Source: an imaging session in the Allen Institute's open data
# A few degrees of gaze change which cells answer a picture

With the eye central, one excitatory neuron in this mouse's primary visual cortex responded to a particular photograph on 60% of its showings and almost never to a second photograph. When the eye was turned a few degrees, the cell responded to the second and largely ignored the first. Many of its neighbours switched on and off with eye position too. Among the cells that answered a picture's appearance, where the eye pointed explained more of the flash-to-flash variation in responses than running, arousal or repetition did.

This was the mouse's first day with these photographs, and she was meant to be earning water by reporting when they changed. She stopped after five minutes. The remaining 55 minutes show how the upper cortex handles new pictures when nothing is being done with them.

## The circuit and the experiment

Layer 2/3 of primary visual cortex (V1) receives visual input largely through layer 4 and passes it to higher visual areas. Each of its excitatory cells responds to a pattern in a limited part of the retinal image, its receptive field. Local inhibitory cells, including the parvalbumin, somatostatin and VIP types, regulate that response.

The mouse was a six-month-old female whose excitatory neurons carried the calcium indicator GCaMP6f. One plane, 175 µm deep, was imaged 31 times a second while she was head-fixed on a running disc. Eight photographs, called A to H here, were flashed for 250 ms with 500 ms of grey between flashes. One picture repeated for a block of typically 12 flashes before another replaced it, and about 4% of flashes were omitted. Five minutes of grey screen preceded and followed the hour, and a short film ended the session. The mouse had been trained on other pictures. After five free rewards she licked for 11 of the first 14 scored changes, then licked only sporadically and earned nothing on the remaining 317.

The field was dim and unevenly visible. Of 88 candidate cells, 47 were distinct sources of clear calcium events, meaning transients at least five times the noise. A few may be dendrites. Events probably reflect bursts, so a silent cell may still fire single spikes. Light from the screen also reached the detector. It confirmed the stimulus timing to within one frame and has been subtracted. The neuropil, the mesh of axons and dendrites between cell bodies, provides a pooled signal from many more neurons.

Thirty-one cells followed the flashes, where scrambled timing gave at most one. Twenty-three **onset cells** responded when a picture appeared, five **offset cells** when it vanished, and three **gap cells** late in the grey interval. All measurements below come from this one session, and work by others is marked as such.

## 1. Eye position switches cells on and off

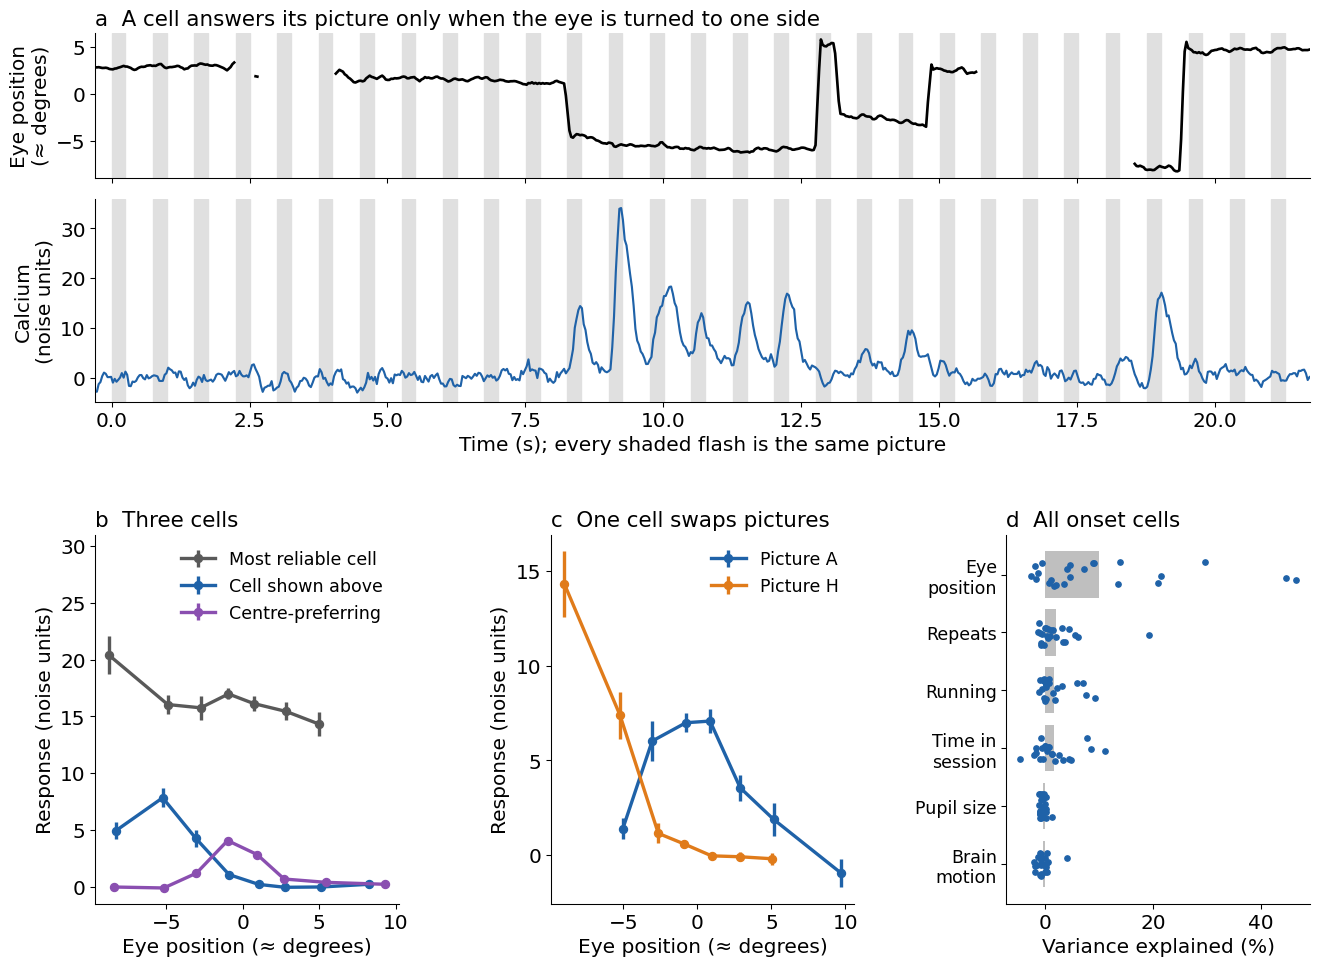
The eye jumped about seven times a minute and rested in between. Its positions spanned roughly 12 degrees horizontally and 3 vertically. These angles are estimates from the size of the eye.

Fifteen of the 23 onset cells depended on eye position, beyond any effect of running, pupil size, repetition, elapsed time or brain motion. The cell in panel a stayed silent through eleven flashes of its preferred picture and began responding as soon as the eye moved (breaks in the eye trace are lost tracking). Over the hour it produced an event on 48% of flashes when the eye was about 4 degrees or more to that side, and on under 1% when the eye was central or turned the other way. In another cell the contrast was 79% of 62 flashes against one flash in 384.

On held-out blocks, eye position accounted for an average of 10% of the variance in an onset cell's response to its preferred picture (panel d). The median was 5% and the maximum 47%. Repetition, running and elapsed time each accounted for about 2%, and pupil size and brain motion added nothing. Most of the variance, which includes measurement noise, remained unexplained. Slow drift cannot produce the gaze effect, because in 19 of 23 cells the response tended to shift in the predicted direction between consecutive flashes when the eye jumped. Gaze mattered little to the offset cells, and in the pooled neuropil it explained about 1% of the variance, against 8% for repetition.

The likely mechanism is that the eye slides a different part of the photograph onto each receptive field. The cell in panel c is the best evidence. With the eye central, it responded to 60% of flashes of picture A and 1% of picture H. With the eye turned, the figures were 6% and 66%. A signal that merely turned the cell's gain up or down could not reverse its preference.

Two observations qualify this. Eight of the 15 cells favoured one side, seven the centre (where the eye usually rested, making such cells easier to find) and none the opposite side. The neuropil also responded more on the favoured side. A shared influence of gaze may therefore add to the retinal one. And the most reliable cell, which responded to 98% of flashes of its picture, did so strongly wherever the eye pointed (panel b). It may be driven by a large, uniform feature, though that is a guess.

## 2. Each onset cell answers about one picture in eight

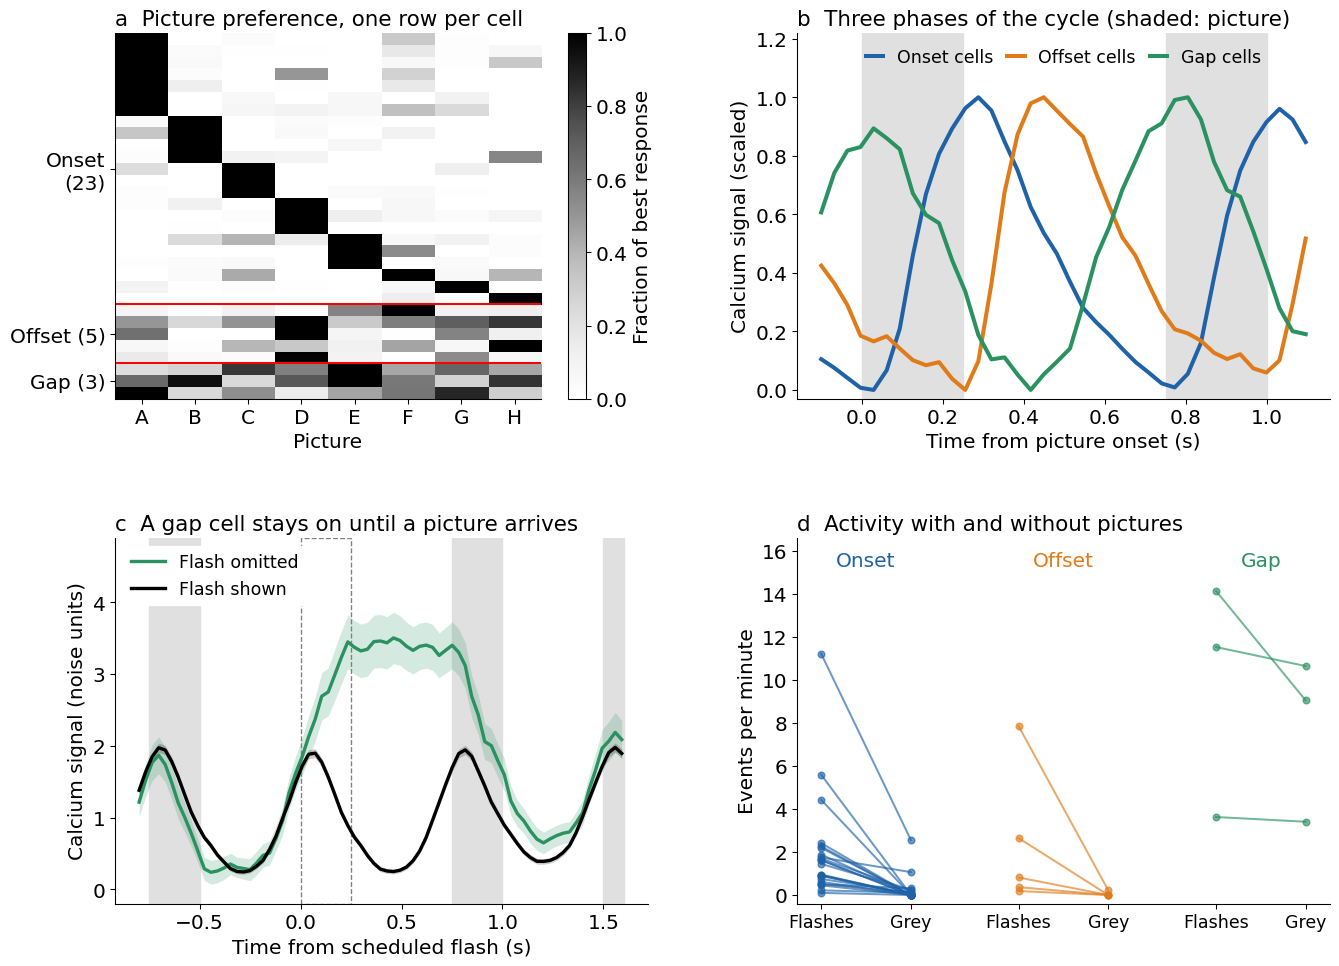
Although the pictures were new, the onset cells were sharply selective (panel a). In 21 of 23, no second picture reached half of the best response. The runner-up evoked a median of 13% of the best, and every onset cell kept its favourite in two independent halves of the data. Each picture had at least one cell, and picture A had seven.

Large responses were infrequent. The median onset cell produced a clear event on only 11% of flashes of its own picture. That is a floor in so dim a field, since in 20 of the 23 the remaining flashes still evoked a small average response. Events came in streaks: among the more active cells, the chance of an event was 43% after an event on the previous flash and 7% otherwise. An eye that holds still for several flashes would produce such streaks. Gaze and the other measured factors accounted for about a third of the correlation between successive responses.

Activity was also shared out unequally. The median active cell produced 0.7 events a minute and the busiest nearly 13. Five cells supplied 53% of all 6,112 events. Within one bright cell, event size commonly varied fivefold, so responses were graded. An average flash drew an event from 0.8 of the 47 cells.

Even so, these cells identified the picture on 76% of single held-out flashes, against 12.5% by chance. Responses too small to count as events probably contributed. The code partly survived a shift of gaze: patterns seen with the eye central identified 69% of flashes with the eye on the favoured side and 50% on the other.

Other work, in anaesthetised mice, found that about 2.5% of V1 neurons respond to a given natural image and that a small set of them suffices to represent it (Yoshida and Ohki, 2020). The probable basis is a high effective threshold, so that a cell bursts only when the picture closely matches its receptive field. The same threshold would make a small shift of gaze decisive. The indicator, by favouring bursts, probably sharpens both effects.

## 3. Three cells are active between pictures

The three groups took turns within each cycle (panel b above). Onset cells reached half their peak a median of 140 ms after the picture appeared. Offset cells did so about 90 ms after it vanished. Gap cells took 315 to 405 ms after it vanished, peaked as the next picture arrived, and then fell. These times include the lag of the indicator. Selectivity loosened along the sequence: on a sparseness scale where 1 means a single effective picture and 0 means all alike, the medians were 0.91, 0.67 and 0.19.

A rise before each flash looks like anticipation, and the 197 omitted flashes test that idea. All three gap cells stayed active when the picture failed to come. Only one kept climbing, to about twice its usual peak, where it stayed until the next real picture cut it off (panel c). No other cell showed a clear omission response.

The simplest reading is that pictures inhibit these cells and grey releases them. They were active on a steady grey screen, where there was no rhythm to anticipate. Their mean rate dropped from 7.7 events a minute there to 1.9 during the film, which has no gaps. Release is not the whole account, however. In two of them, the size of the rise varied five- to sixfold with the picture just seen. The climbing cell was also more active during omissions than during running on steady grey, at 32 against 18 events a minute. A rebound from inhibition could explain both facts, but a small expectation signal is not excluded.

In other mice doing this task, such ramps were typical of VIP inhibitory cells with familiar pictures, largely absent from them with novel pictures, and rare in excitatory cells (Garrett et al., 2020). Here they appeared in three cells of an excitatory line, on the first day with new pictures.

## 4. Without pictures, the picture cells fall silent

On the grey screen, most cells that answered pictures were nearly silent (panel d above). Onset cells fell from a mean of 2.0 events a minute during the flashes to 0.2, and 15 of the 23 produced no event in more than nine minutes. Running did not revive them. The five offset cells produced two events between them. The three gap cells, by contrast, supplied 217 of the 331 events in the whole field.

Cells with similar picture responses showed no tendency to fluctuate together on grey. The average pairwise correlation was 0.005 and was unrelated to similarity of tuning. With so few events this is a weak test, and it says nothing about shared input below threshold. At the level of bursts, though, spontaneous and picture-driven activity belonged largely to different cells. Probably the onset cells rest far below threshold, while the gap cells rest near it.

Silence also depended on what was shown. The film drove 14 of the 47 cells repeatably, and only six of those were onset cells. The largest transient of the session came during the film, from a cell that did not follow the flashes at all.

## 5. The neuropil adapts at once, and single cells at their own pace

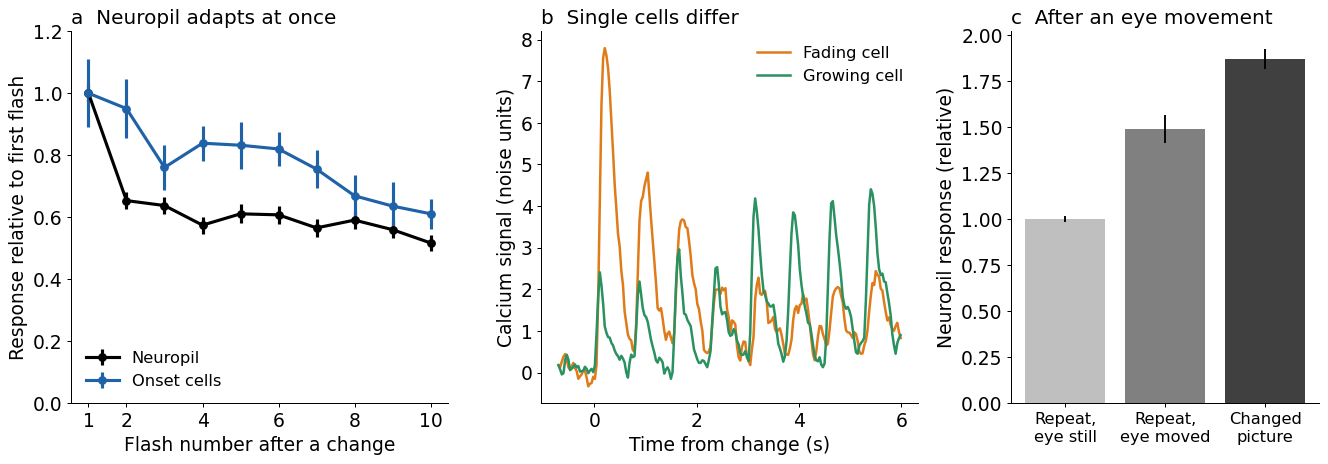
When a picture repeated, the neuropil response fell to 65% on the second flash and averaged 57% on flashes six to ten (panel a). This drop occurred for all eight pictures and was just as large after the mouse stopped working. The extra response to a changed picture therefore needs neither a lick nor a reward.

The onset cells adapted more slowly. They kept 95% of their response on the second flash and 70% on flashes six to ten, or 83% allowing for calcium left over from earlier flashes. Seven declined clearly, one of them to a quarter of its first response. One grew 2.7-fold (panel b). These effects held when gaze and running were taken into account. Sustained cells are easier to detect, however. Cells picked for their first-flash response kept 82% and then 58%, falling more gradually than the neuropil but just as far.

Depression at synapses carrying the picture is a plausible cause of the fast drop. Consistent with this, the longer pause of an omitted flash raised the next neuropil response by about a third, though the fading of leftover calcium may account for much of that. The onset cells were too variable to show whether they also recovered. Other work shows that V1 pyramidal cells can either depress or sensitise, according to the balance of their parvalbumin and somatostatin inputs (Heintz et al., 2022). That could produce the variety seen here.

An eye movement partly imitated a change of picture (panel c). After a jump of about 3 degrees or more, a repeated picture evoked a neuropil response 49% larger than usual, compared with 87% for a real change. Moving the image onto fresh, unadapted inputs would do this. However, eye movements often coincided with the start of running and a widening pupil, and allowing for state and gaze cut the boost to 27%. Eye movements on the grey screen also produced a small rise, and V1 is known to receive a non-visual eye-movement signal from the pulvinar (Miura and Scanziani, 2022). Release from adaptation is thus likely to be only part of the cause.

## 6. Running scales onset responses and nearly gates some offset responses

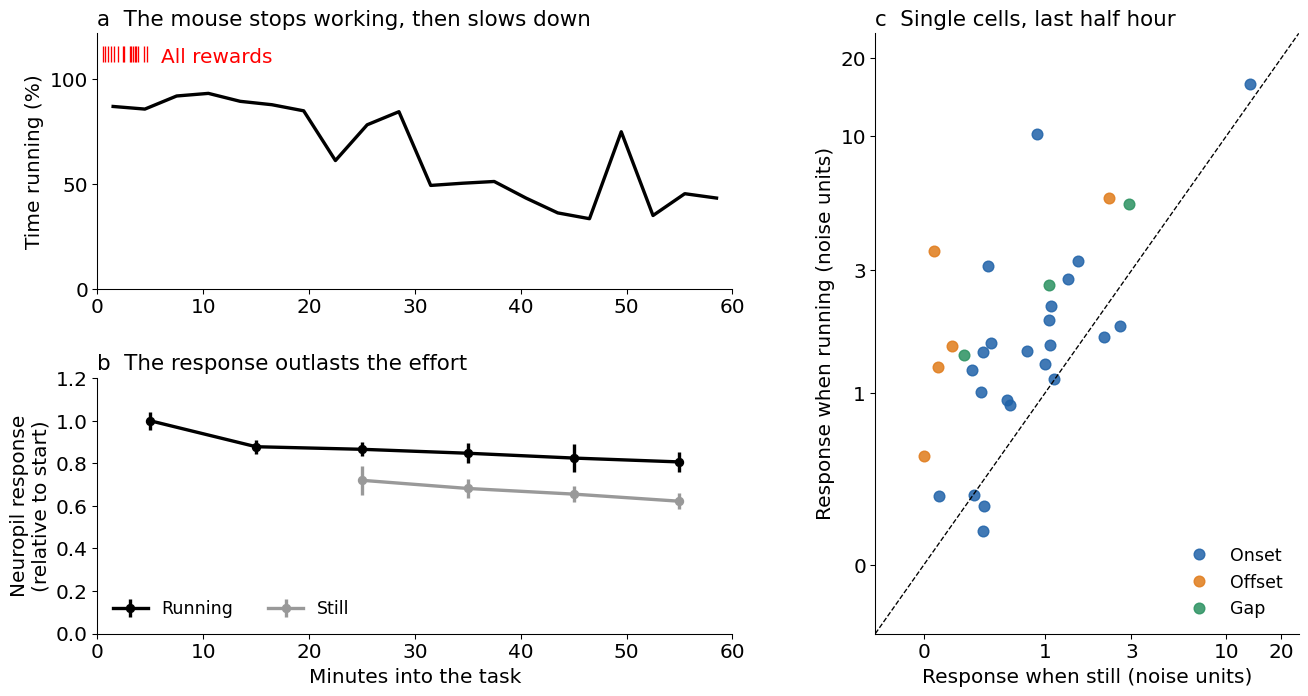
The mouse ran for 65% of the hour, at about 30 cm/s. Onset responses were 1.6 times larger during running than at rest (95% interval 1.3 to 1.9), and neuropil responses 1.3 times larger. The ratios were nearly the same within the last half hour, when running and rest alternated (panels b and c; the axes of c compress large values). Pupil size added nothing once running was known.

The five offset cells were far more dependent, responding on average about six times more strongly during running, although the most active of them only doubled. One produced an event after 35% of 358 flashes of its picture while the mouse ran, and after none of 170 while she stood still. Gap responses more than doubled, while the most reliable onset cell gained only about 20%. Across the population, the cells identified the picture on 82% of running flashes and 59% of stationary flashes in the last half hour.

Enhancement by running is well established. It is often attributed to VIP cells relieving inhibition, although the inhibitory cells themselves do not all behave as that account predicts (Pakan et al., 2016). A common increase in drive, acting on cells at different distances from threshold, would leave a strongly driven cell almost unchanged and switch a marginal one on. Whether offset responses are generally this dependent on running cannot be settled from five cells.

## 7. Responses outlast the task and fade only modestly

The end of the mouse's effort left no clear mark on the neuropil. During running, its response in the five working minutes was 1.04 times that in the following ten or so (interval 0.89 to 1.17). The working period was brief and full of premature licks, so a modest effect of attention could have been missed.

Novel pictures are known to evoke more activity than familiar ones (Garrett et al., 2020), so responses might be expected to fade over roughly 570 showings of each. Onset responses were indeed 26% smaller in the last 20 minutes than in the first 20. But the mouse also ran about half as much by then. Comparing running with running, the decline was 11%, compatible with anything from a 30% fall to a 7% rise. The neuropil declined by a similar but more reliable 14%.

The very first block of a picture evoked about 20% more neuropil activity than the next nine, though not for every picture, and the onset cells showed no general first-sight boost. The most striking exception responded to its picture's first block 4.6 times more strongly than afterwards. The eye, however, had been resting on that cell's favoured side. Against later flashes seen from that side, the excess was only 1.5-fold.

Individual cells did drift. Five grew markedly stronger over the hour and three weaker. The resting brightness of some cells also rose or fell by 30 to 40%, so a shift of the focal plane is at least as likely as plasticity. The population pattern survived: responses from the first 20 minutes still identified the picture on 72% of running flashes in the last 20.

Whatever makes pictures familiar to this circuit may need more than one hour of unrewarded viewing, perhaps reward or sleep. That is a guess, since no familiar pictures were shown for comparison. Within this hour the picture mattered most. Of the other things measured, gaze came next for onset cells, running for offset cells and repetition for the neuropil.

